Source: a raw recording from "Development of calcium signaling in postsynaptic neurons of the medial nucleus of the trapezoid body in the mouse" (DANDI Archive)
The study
The MNTB is a relay of glycinergic neurons in the auditory brainstem, each driven by a giant glutamatergic synapse, the calyx of Held. The authors image calcium in slices from mice aged one day to three weeks, spanning hearing onset (about day 12), during receptor agonists or trains of electrical stimuli, to ask how receptor-mediated calcium signalling changes with age.

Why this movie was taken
It is one of many recordings across ages and agonists, not chosen for what it shows. Here DHPG, an agonist of group I metabotropic glutamate receptors, is applied to a slice from a female mouse at postnatal day 13; time and dose are not stored. Widefield GCaMP fluorescence brightens as calcium rises. Left: fluorescence, not bleach-corrected. Right: smoothed dF/F against the first 40 s, roughly bleach-corrected using the last 40 s (black -4.2%, dark grey none, white +12.6%); background not subtracted. Motion is uncorrected: paired light and dark edges suggest movement, slowly darkening cells may be bleaching, and bands or uniform shifts may be optical. 100 frames, 0 to 594.8 s, about 6 s apart (every second raw frame, pixels binned 4x4), so brief events can be missed. Scale not recorded; view may be rotated or mirrored.

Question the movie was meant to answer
Does calcium in MNTB cells change during a recording with DHPG at this age, and if so when, where and in which cells?

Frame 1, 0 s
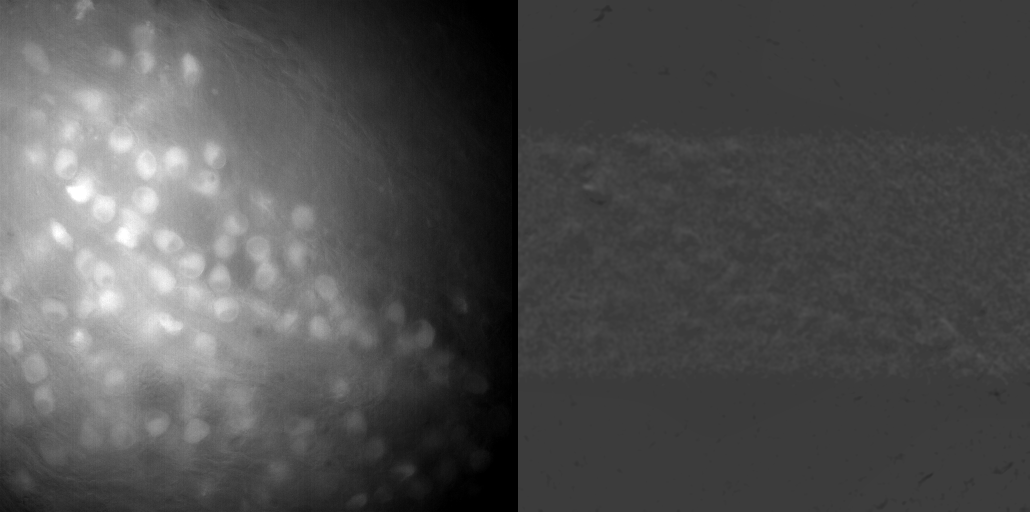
The MNTB principal neurons appear to be near their resting calcium level, and nothing here shows a drug response. Dozens of compact, rounded somata are scattered among fine fibres, probably trapezoid body axons. Many have a dimmer, rounded, off-centre area inside brighter cytoplasm, as expected when GCaMP is largely kept out of an eccentric nucleus. Brightness differences between cells could reflect expression, depth or illumination as much as calcium.

In this nucleus, each neuron is normally driven by one calyx of Held, whose glutamate opens fast AMPA and NMDA receptors, and the neuron relays well-timed spikes as glycinergic inhibition. Calcium enters through NMDA receptors and voltage-gated channels, then pumps, exchangers and the ER clear it. No calyx can be made out here.

DHPG bypasses the calyx. MNTB neurons carry group I receptors (mGluR1/5), which depolarise them and raise their excitability in other studies (reviewed in PMC7674593). In other neurons these receptors act through Gq and phospholipase C to make IP3, which releases ER calcium, sometimes followed by entry across the membrane. At day 13, just after hearing onset, the question is whether calcium rises, and in which cells.

The dF/F is close to zero with no cell-shaped signal, partly because this frame belongs to its own baseline; the straight-edged horizontal band crosses cells and fibres alike, so it is optical.

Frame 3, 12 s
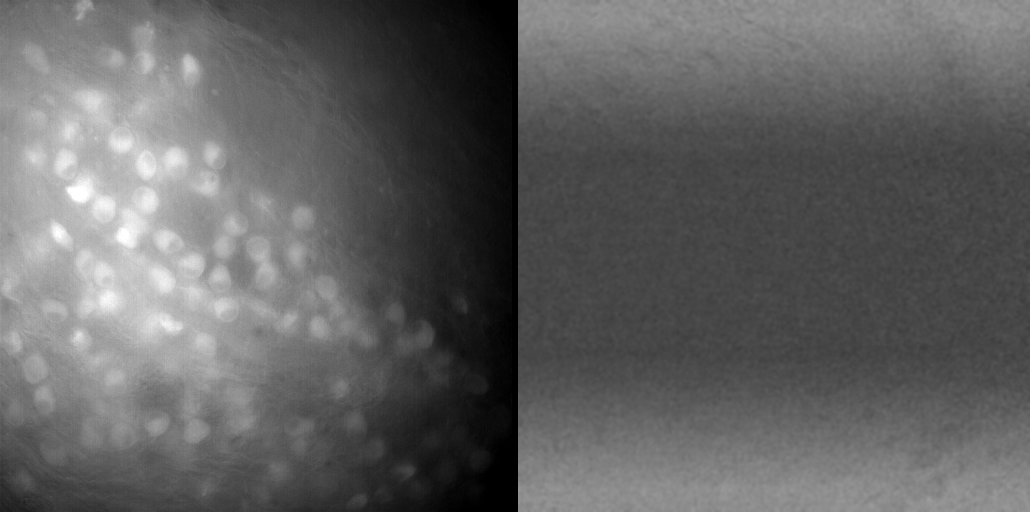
The MNTB neurons show no detectable calcium change over these 12 s. No soma or group of somata stands out from its surroundings in the dF/F, and the same cells keep their relative brightness and dimmer, nucleus-like interiors in the raw fluorescence. IP3-driven ER release would be expected to light up individual cell bodies, probably at different times according to their receptors and store filling, and nothing like that appears.

The signal that has risen by several percent along two opposite edges of the field by 6 s, and stays up at 12 s, spans cells, fibres and the dim cell-poor tissue alike, so it is optical rather than a calcium wave.

This quiet period fits neurons at rest before DHPG reaches them, but with the application time unknown it cannot show that they lack a response. Small responses near those edges would also be hard to separate from the optical shift.

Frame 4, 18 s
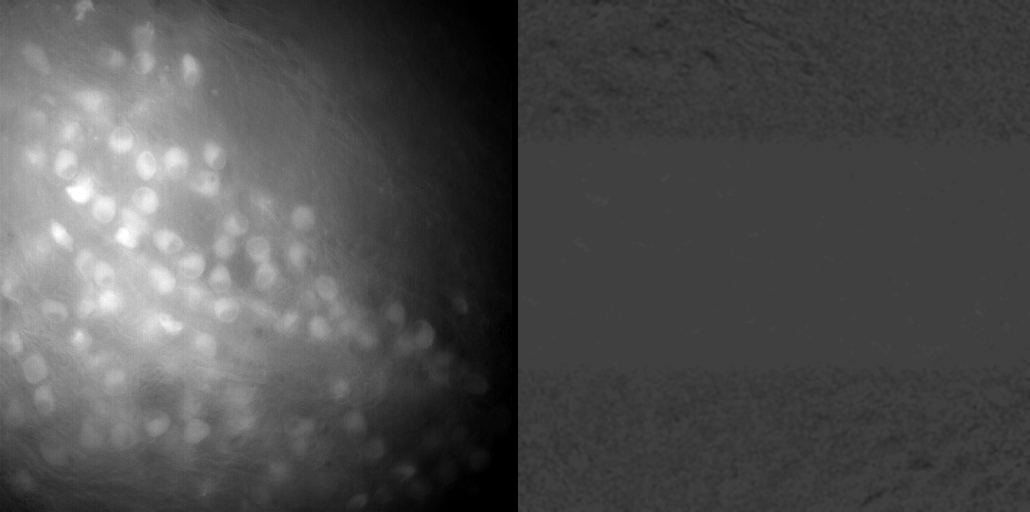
The MNTB neurons still show no detectable calcium response at 18 s. No soma brightens or dims as a unit, and the raw fluorescence keeps the same bright cells with the same dimmer interiors.

The rise along the two opposite edges has disappeared within one 6 s interval, falling together across somata, fibres and cell-poor tissue. This strengthens the optical reading: calcium cleared by pumps, exchangers and ER uptake should decay within individual cells at differing rates, not reset along straight boundaries that ignore anatomy.

The central cells look almost perfectly flat, but probably because this frame nearly matches the baseline it is compared with, so the flatness is not independent proof of quiet. The faint specks there and the fine streaks toward the edges do not fill cell bodies; slight tissue movement or noise explains them better than ER release. Whether DHPG has reached the neurons yet remains unknown.

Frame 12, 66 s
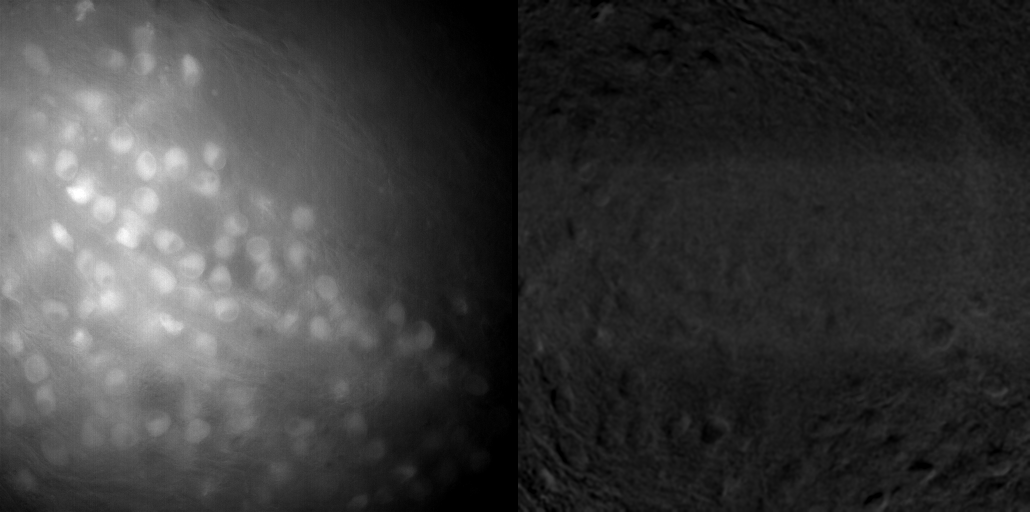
The MNTB neurons still show no convincing calcium response by 66 s. No soma brightens as a whole, and the same cells keep their relative brightness and dimmer interiors. DHPG-driven ER release should raise GCaMP fluorescence throughout the cytoplasm of responding neurons, but here individual somata show only thin paired light and dark rims.

Those rims strengthen gradually from about 36 s and persist, mainly among cells and fibres toward the margins of the field, so the slice is probably shifting or deforming slightly. A solution change could cause this, but it cannot be used to time the drug's arrival.

The dF/F has also slipped about 1 to 3% below baseline in somata, fibres and cell-poor tissue together. Imperfectly corrected bleaching or a lamp change explains this better than neurons lowering their resting calcium. The edge bands returned briefly at 24 and 60 s, again ignoring cell boundaries. Responses of a percent or so, or lasting less than 6 s, could still be missed.

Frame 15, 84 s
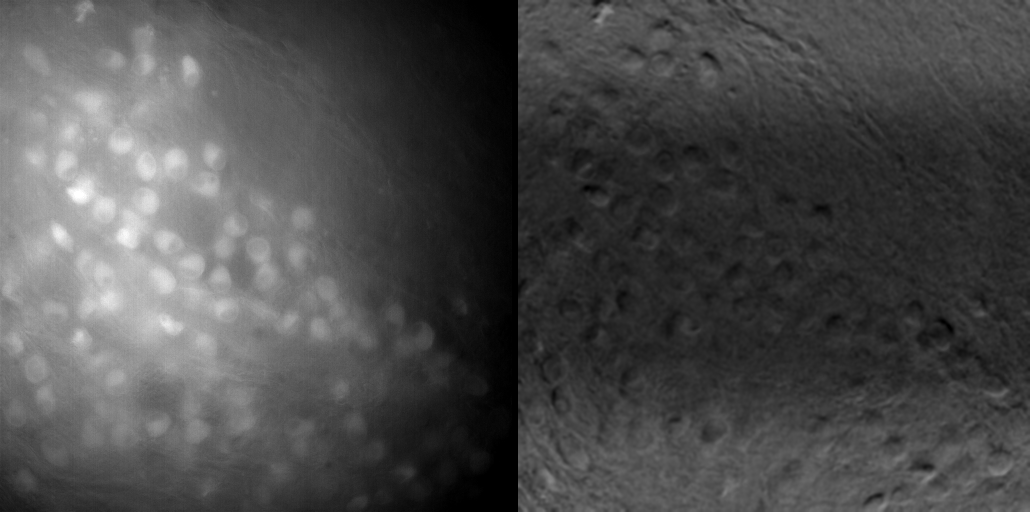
The MNTB neurons still show no convincing calcium rise by 84 s, but the tissue around them is moving more. From 78 s, and clearly at 84 s, somata in the middle of the nucleus acquire the rims seen earlier mainly toward the margins. Most are dark on one side and lighter on the opposite side, in a similar direction from cell to cell. A small displacement of the cell bodies produces that pattern, whereas IP3-driven ER release should brighten the cytoplasm of each responding neuron. A few somata also look slightly darker inside, which slight defocus or bleaching explains more simply than a fall in resting calcium.

Slow settling or swelling of the slice, or a change in bath flow, could move the cells; none of these can be identified here, so the movement does not mark DHPG's arrival. Somata, fibres and cell-poor tissue near two opposite edges brighten together at 72 s, darken at 78 s and brighten again at 84 s, which is optical flicker rather than cellular signalling. Weak somatic responses are now harder to exclude.

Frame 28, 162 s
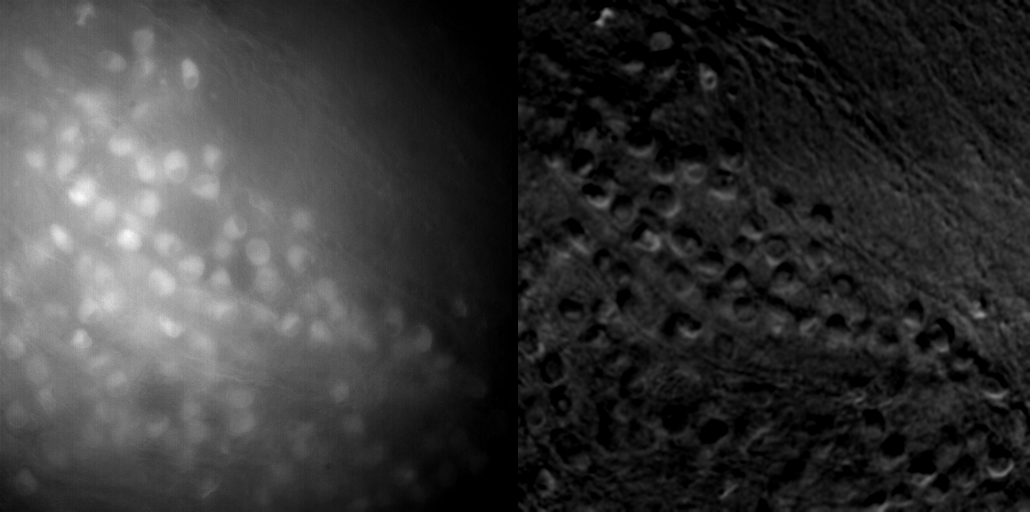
The MNTB neurons still show no convincing DHPG-driven calcium rise by 162 s; instead the slice keeps drifting. From 84 s the somata's rims deepen steadily into crescents, mostly dark on one side and light on the opposite side in the same direction, while the raw cell outlines soften. The pattern of somata has moved by about a tenth of a soma diameter, with some loss of focus, perhaps from swelling or settling. IP3-driven ER release should brighten whole cell bodies, and would not favour the same side of every neuron.

One soma at the outer margin of the cluster does look lighter throughout from about 108 s, and a neighbour becomes a bright ring around a dark nucleus. Both also change sharpness in the raw image, so they are candidates at best. On the opposite side, an oval soma and a neighbour are losing local signal, more plausibly from defocus than from lowered calcium; other somata there look wholly dark at 162 s mainly because the tissue around them has dimmed too.

The edge brightening drops out between 144 and 150 s, returns at 156 s and is gone again at 162 s, across cells and fibres together, an optical shift. Mid-field tissue also sinks from near baseline at 126 s to almost 2% below it.

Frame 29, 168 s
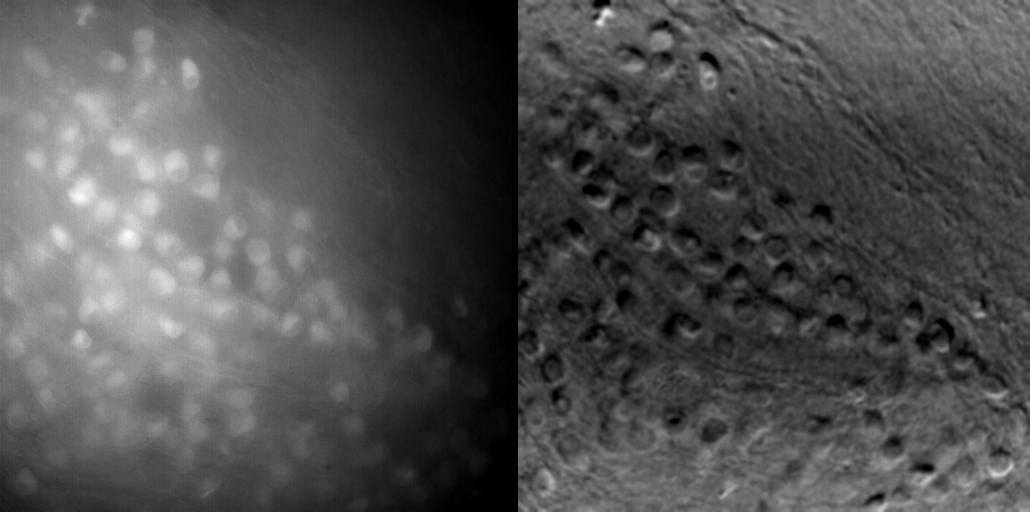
The MNTB neurons show no cell-specific calcium response between 162 and 168 s. The dF/F rises by nearly 6% toward two opposite edges, but somata, trapezoid-body fibres and cell-poor tissue brighten together within one 6 s interval. It is the recurring optical shift again: IP3-driven ER release in individual neurons should lift their bodies above their surroundings, and none newly does so.

The central neurons and the tissue between them also lift, by just under 1%. A step this small and this uniform has no cellular signature and cannot be read as a drug effect on its own.

The crescents on the central somata keep their shape and direction, so the accumulated displacement persists without an obvious new jump. The pale soma and its ring-like neighbour at the cluster margin rise with the tissue around them, giving no new support for a response.

Most of the somata that looked black near one edge regain grey, leaving at most a small dark patch, so they had not lost calcium. The oval soma does stay darker throughout than its surroundings, probably from defocus or bleaching rather than lowered calcium.

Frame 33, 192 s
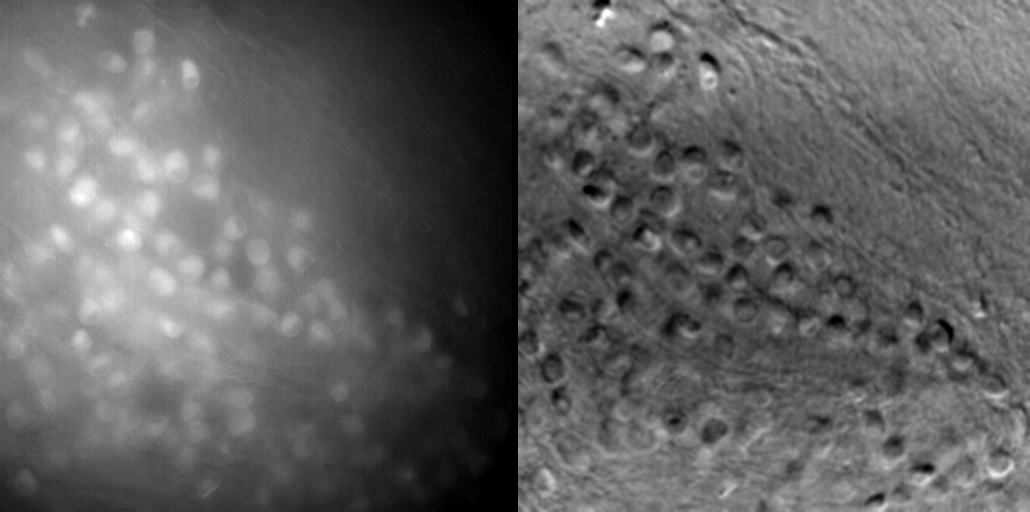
The nucleus as a whole brightens between 168 and 192 s, while no MNTB neuron lifts above its neighbours. In mid-field, away from the flickering edges, dF/F climbs from about 0.7% below baseline to 1.4% above it, in somata, the neuropil between them and the fibre-rich, cell-poor tissue alike. There is no spreading front, though the cell-poor side is slightly ahead.

A change in illumination or background light would do this. So could a diffuse calcium rise in dendrites, axons, glia or out-of-focus cells, which widefield imaging spreads across the field. A shared rise of this size cannot be assigned to either, and cell-by-cell contrast cannot exclude the second.

Against ER release confined to a few strongly responding neurons, the central somata keep the same one-sided crescents, so displacement has largely held since 168 s. The pale soma at the cluster margin, its ring-like neighbour and the oval darker soma keep steady offsets that began with the drift, which fits focus or position better than a calcium transient.

The edge brightening vanishes at 180 s, returns at 186 s and persists at 192 s; that part is the recurring optical flicker.

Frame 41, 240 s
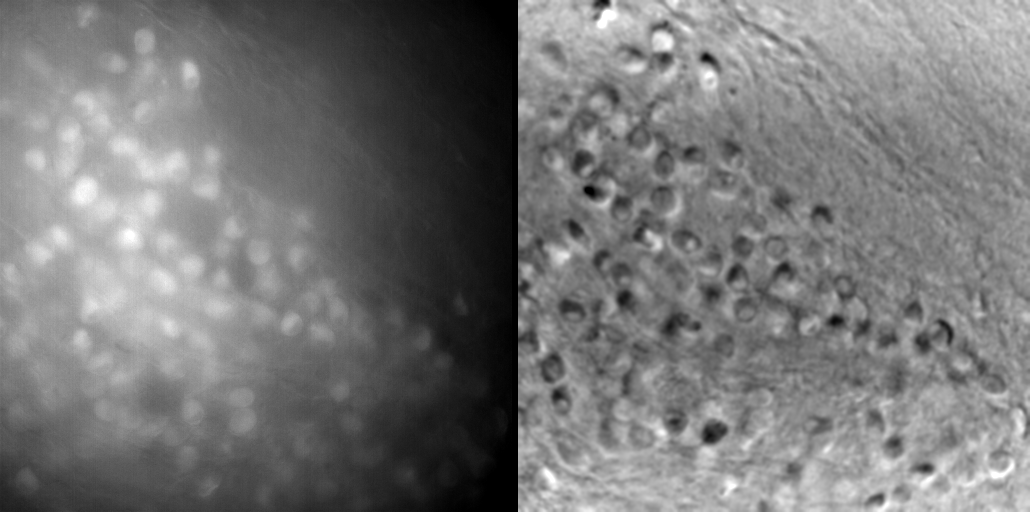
The nucleus brightens further between 192 and 240 s, and this shared rise, not a response of separate neurons, is the largest signal so far. Mid-field dF/F climbs from about 1.4% to a plateau near 3.9% from 222 s, in somata, neuropil and cell-poor tissue together. Most central somata lag their surroundings by about 1%, so they do not drive it. Illumination could cause this, but a diffuse DHPG response cannot be excluded: in this study's day-7 DHPG recording, a much larger rise also fills somata and surrounding tissue almost equally.

The slice also moves. From about 204 s the somata slip partly back toward their starting place, and by 240 s they are moving away again, which explains why many central crescents soften.

A few pale, rounded somata emerge around the dark oval soma by 210 s. At the cluster's opposite flank a soma brightens from about 204 s, gaining roughly 3% over its surroundings by 234 to 240 s, and becomes clearer in the raw fluorescence. ER release followed by calcium entry could produce this, but other somata blur and the oval soma darkens as these grow clearer, so a change in focal depth probably explains much of it.

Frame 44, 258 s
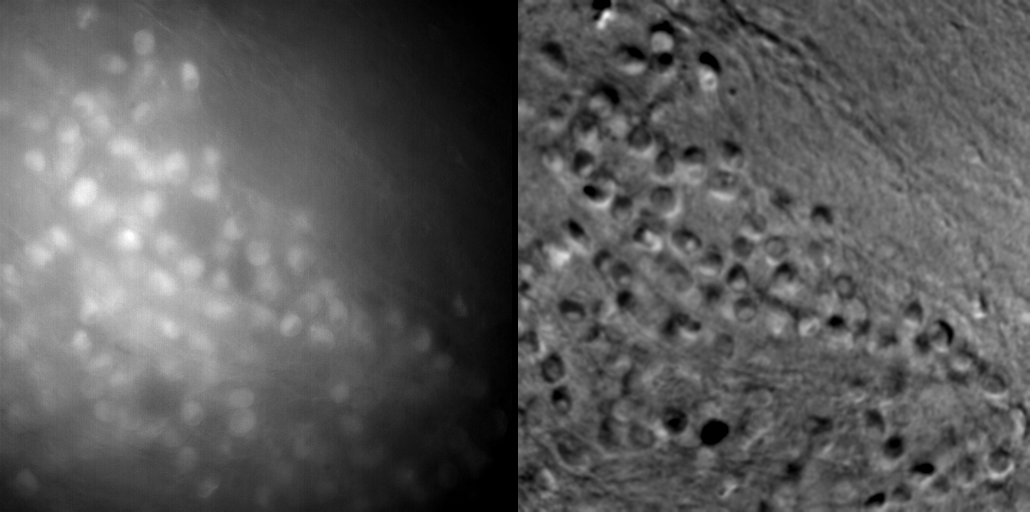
The MNTB neurons show no new calcium rise between 240 and 258 s; the clearest cell-specific change is a loss of signal in the oval soma. It darkens progressively at 246 and 252 s, while the tissue around it changes much less, and is uniformly dark by 258 s, so the general dimming at that point explains only part of the loss. A cell leaving focus remains likely, since the raw fluorescence shows no distinct bright body there. GCaMP leaking from a damaged neuron is possible, whereas a fall in resting calcium confined to one cell is not what DHPG-driven ER release predicts.

Between 252 and 258 s, axons, cell-poor tissue and somata toward two edges dim together, another optical shift. The pale somata beside the oval cell dim with their surroundings but keep a faint contrast, so part of their earlier lift was optical. Several crescents deepen, suggesting renewed movement.

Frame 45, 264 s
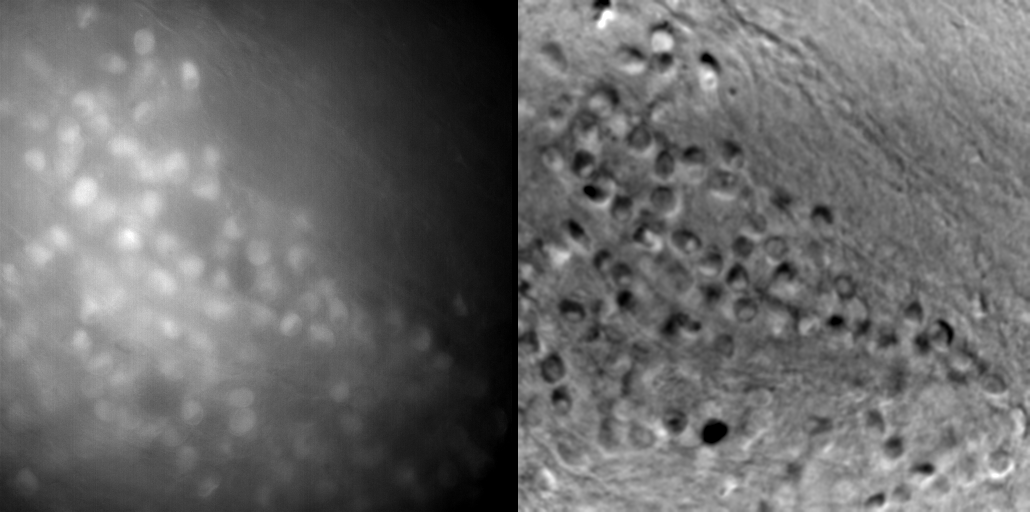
The MNTB neurons show no convincing calcium response between 258 and 264 s. Tissue toward two opposite edges brightens again within one interval, reversing the dimming seen at 258 s, and it does so in somata, trapezoid-body axons and cell-poor tissue alike, while the central neurons barely change. IP3-driven ER release would have to lift responding cell bodies above their neighbours, whereas here the dark somata near one edge simply become paler along with the tissue around them. That is the recurring optical shift, not recovery of their calcium.

The oval soma stays fully dark while its surroundings lighten slightly, so its loss is local and not part of the flicker; it sits at the display's floor, so any further decline would be hidden. The central crescents keep their shape and direction, which suggests the displacement is holding. The pale somata beside the oval cell gain no contrast, leaving their case for a DHPG response no stronger.

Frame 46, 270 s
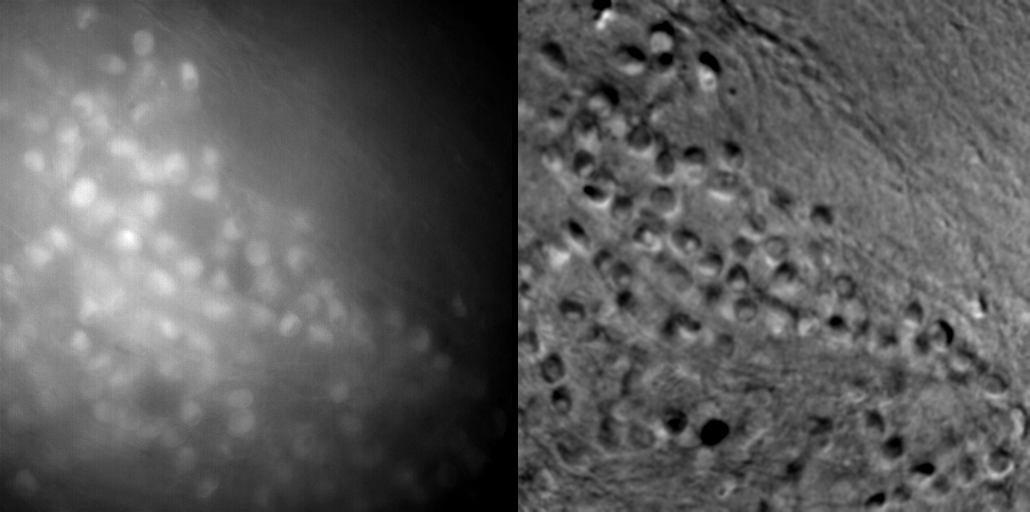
The MNTB neurons show no new calcium rise between 264 and 270 s. The dimming toward two opposite edges returns within one interval, lowering somata, trapezoid-body axons and cell-poor tissue together and undoing the brightening at 264 s, while the central neurons change little. Calcium leaving the cytoplasm through pumps and ER uptake would fall within individual responding cells, so this is the same optical flicker.

The soma beside the oval cell looks darker, especially in its interior, but the tissue around it falls as well, so most of that step is probably shared dimming rather than a second cell losing signal. The oval soma remains at the display floor whichever way the flicker goes, consistent with a lasting local loss. The pale somata near it sink toward grey with their surroundings, which further weakens them as candidates for sustained DHPG-driven ER release. The central crescents keep their direction, so the displacement persists.

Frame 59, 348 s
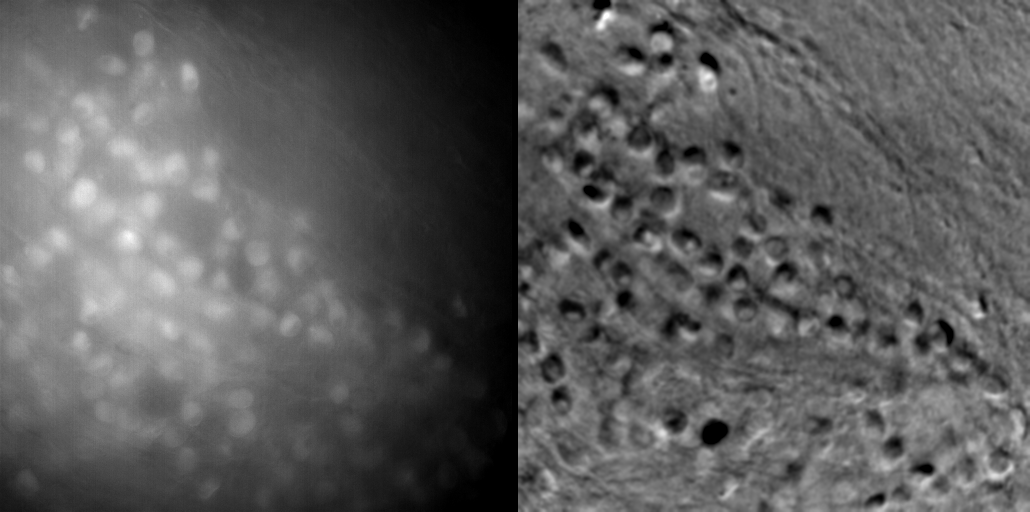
The nucleus loses the brightness it had held through 270 s, and no MNTB neuron shows a new DHPG-like rise by 348 s. Mid-field dF/F falls from about 3% to just below baseline by 288 s, mostly between 276 and 288 s, then returns only to about 2% by 306 to 324 s. Somata, the tissue between them and the edges all fall, though the edges stay lighter. So abrupt a fall and partial rebound, shared by every structure, looks like illumination at least in part; a diffuse calcium signal decaying underneath cannot be separated from it. It is not evidence of inhibition or store depletion.

The flank soma fades in the same period. Its excess over the surrounding tissue drops mainly between 264 and 288 s and then changes little. Pumps and ER uptake clearing calcium would fit, but so would a small focus change, and no group of neurons rises and falls with it, which weakens it as a drug response.

The crescents keep their direction, with small back-and-forth movements and little net drift. The oval soma stays at the display floor, a lasting local loss. Its neighbour has a lighter interior again, supporting shared dimming at 270 s, although its raw contrast remains well below what it was at the start.

